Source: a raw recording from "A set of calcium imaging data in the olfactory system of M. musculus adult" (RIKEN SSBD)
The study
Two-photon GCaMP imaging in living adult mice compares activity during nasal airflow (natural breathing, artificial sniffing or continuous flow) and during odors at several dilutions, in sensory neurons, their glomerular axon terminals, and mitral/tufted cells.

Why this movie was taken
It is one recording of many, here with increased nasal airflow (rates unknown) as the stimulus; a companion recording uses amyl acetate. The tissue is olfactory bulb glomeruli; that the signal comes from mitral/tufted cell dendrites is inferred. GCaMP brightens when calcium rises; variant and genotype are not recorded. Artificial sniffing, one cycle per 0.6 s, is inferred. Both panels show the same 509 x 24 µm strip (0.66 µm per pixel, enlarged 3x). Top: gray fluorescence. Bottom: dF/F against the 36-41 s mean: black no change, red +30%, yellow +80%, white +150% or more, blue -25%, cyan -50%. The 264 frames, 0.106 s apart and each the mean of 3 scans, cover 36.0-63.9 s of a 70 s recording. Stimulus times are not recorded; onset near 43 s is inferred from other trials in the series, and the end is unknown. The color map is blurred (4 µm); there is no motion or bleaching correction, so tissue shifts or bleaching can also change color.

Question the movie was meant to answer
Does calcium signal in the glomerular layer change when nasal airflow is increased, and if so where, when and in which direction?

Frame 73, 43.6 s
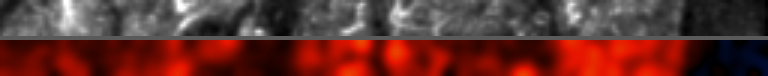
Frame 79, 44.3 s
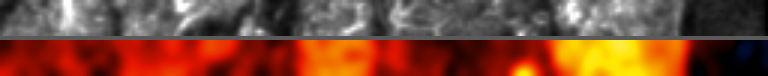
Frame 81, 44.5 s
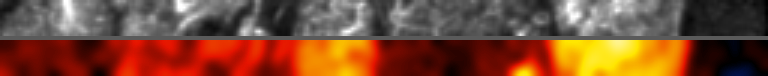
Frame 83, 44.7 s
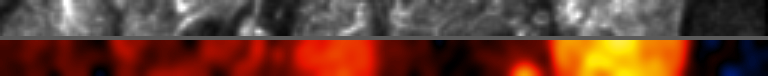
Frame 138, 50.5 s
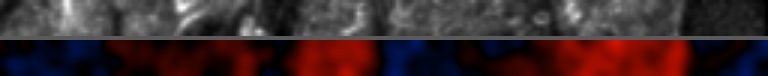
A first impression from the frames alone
Sustained small element embedded in briefly responding neuropil. This profile is already strongly raised at 43.6-44.0 s and stays near 80% at 44.5 s while the surrounding neuropil fades. At 46.3 s it looks at least as elevated as the strongest glomerulus, and it still reaches about 20-30% around 52-55 s, when it is among the most elevated spots in the strip. It may be a juxtaglomerular or tufted cell driven by another glomerulus, for example the strongest one. An external tufted cell with its own bursting is another possibility. It lies at the strip margin, so out-of-focus signal could contribute.

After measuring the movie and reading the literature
Edge spot outlasts its neighbors' response to airflow
One small cell-like spot at the edge of this mouse smell-center recording stayed active longer than the tissue beside it in one trial of stronger nasal airflow, and in one odor trial it responded about as strongly although the most airflow-responsive region nearby did not.

In the olfactory bulb, cells around a glomerulus usually share its input. The first reader noticed a small bright profile at the strip's lower margin that stayed active while the neuropil beside it faded, and suggested a cell driven by another glomerulus, perhaps the strongest one. No z-stack, labeling or repeated airflow trial exists, so cell identity and driver cannot be tested. What follows rests on one spot, one airflow trial and one odor trial.

The observation holds. At about 43.6 s the profile brightens by more than 100% and takes 2.0 s from its peak to halve; the left neuropil halves in 0.7-0.95 s and returns to baseline, the right glomerulus in 1.5 s. At 46.3 s and 52-55 s it exceeds the right glomerulus. None of 2030 patches elsewhere stands out as much from its surroundings in either window. Two things limit this: the middle glomerulus is just as persistent, and around 50 s the spot briefly falls to the level of the right glomerulus.

The profile looks like part of a cell. A 6 um core is cut by the strip's edge, and a weaker arch leads to a second lobe 8-10 um away. Core and lobe share fluctuations beyond the neuropil (0.35 and 0.51; 0 of 225 shifts as large), more than display smoothing gives (0.11), though smoothing contributes. Motion is at most 0.06 pixel. Averaging three scans cannot create a local, seconds-long response. The narrow strip does remove most of the object and perhaps its parent glomerulus.

The odor movie rejects the reader's example. The spot rises by about 130% while the right glomerulus does not respond. That glomerulus explains 83% of the spot's airflow variance but none in odor. There, however, the adjoining left neuropil is also sustained, so the contrast with adjoining tissue was seen in one movie of two. A visible patch about 210 um to the left fits both movies with R2 0.78, against 0.89 within the spot, but its region starts later and lacks the late plateau in odor.

The simplest account is a juxtaglomerular or tufted cell whose parent glomerulus lies outside the strip. A dendrite, a glomerulus edge, or a cell combining glomeruli remain possible.

Such cells are known. The nearest paper, PMC3578271, reports neighboring cells of different sensitivity and 8 of 207 responding with two glomeruli. PMC4219419 and PMC6597857 report diverse persistence and clean-air responses. What is left is one example with an airflow step, and the presumed source paper could not be read.

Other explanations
1. Apical dendrite or tuft branch of a mitral/tufted cell, not a soma: about 22%. For: bright 6 um core rising to the edge. Against: arch and second lobe share its time course beyond smoothing.

2. Edge of a glomerulus just below the strip, or out-of-focus neuropil: about 13%. For: truncated signal, single plane. Against: defocused light would be broad, but the core is 6 um wide with a halo of only about +0.25.

3. Scaled copy of a visible region: about 3%. For: a full scan of the strip finds a patch about 210 um to the left that fits both movies with one scale, R2 0.78 (air 0.82, odor 0.74), not far below the 0.89 shared by the spot's own upper and lower rows. Against: the far-left region's mean starts late in odor (43.43 s against 43.0 s) and its late plateau is 0.01 of peak against 0.35. This shows common timing, not a connection. The left neuropil alone fits odor (0.76) but not air (0.57).

4. Motion, focus, saturation or bleaching: under 2%. Against: shifts at most 0.06 px, stimulus-locked start and end, different neighbors. Depth motion cannot be measured directly.

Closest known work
Nearest: PMC3578271 (opened). Juxtaglomerular cells mostly share tuning with an adjacent glomerulus; neighboring cells can differ in sensitivity; 8 of 207 responded to two odors that activate different glomeruli. Same: one small cell that differs from its neighbors and is active with two stimuli. Left as new: only that one of the stimuli is an airflow step, in one spot.

PMC4219419 (opened): tufted cells adapt quickly to persistent odor; mitral cells and glomerular interneurons have diverse time courses. Different: odor.

PMC6597857 (opened): clean-air inhalation excites 9.5% (22/231) of superficial tufted and 0 of 89 mitral cells; sister tufted cells are diverse. Different: single inhalations, no airflow step.

PMC6397951 (opened): juxtaglomerular onset latencies and heterogeneous time courses. Different: odor.

PMC5890244 (opened): sister mitral/tufted cells respond with diverse timing. Different: spikes, odor.

PMC6175855 (opened): neuropil and cells of one glomerulus, odor and laser. Different: no airflow.

PMC13116878 and PMC12506969 (opened): airflow-driven glomerular activity and bulb inhibition; no cell-by-cell comparison with neuropil in the passages read.

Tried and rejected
- Right glomerulus as sole driver: rejected by the odor movie.
- Copy of left neuropil: rejected by the airflow movie.
- Fixed left-plus-right mixture: incomplete, joint R2 0.75; five regions 0.83.
- Any visible patch as single driver: best is far-left, R2 0.78 against 0.89 within the spot; weakened by odor onset and plateau, not strictly excluded.
- Motion, saturation: rejected.
- Display smoothing as the source of the second lobe: insufficient (0.11 expected, 0.35 and 0.51 found).
- Late rise at 51.4-53 s: post hoc, not relied on.
- Sniff phase: near the middle glomerulus in both movies (329 vs 331 deg; 172 vs 178 deg); no error estimate, weak.
- Onset lag: one-frame differences, not interpretable at 0.106 s.
- A check failed on an import; a check stopped part-way and was completed in checks.

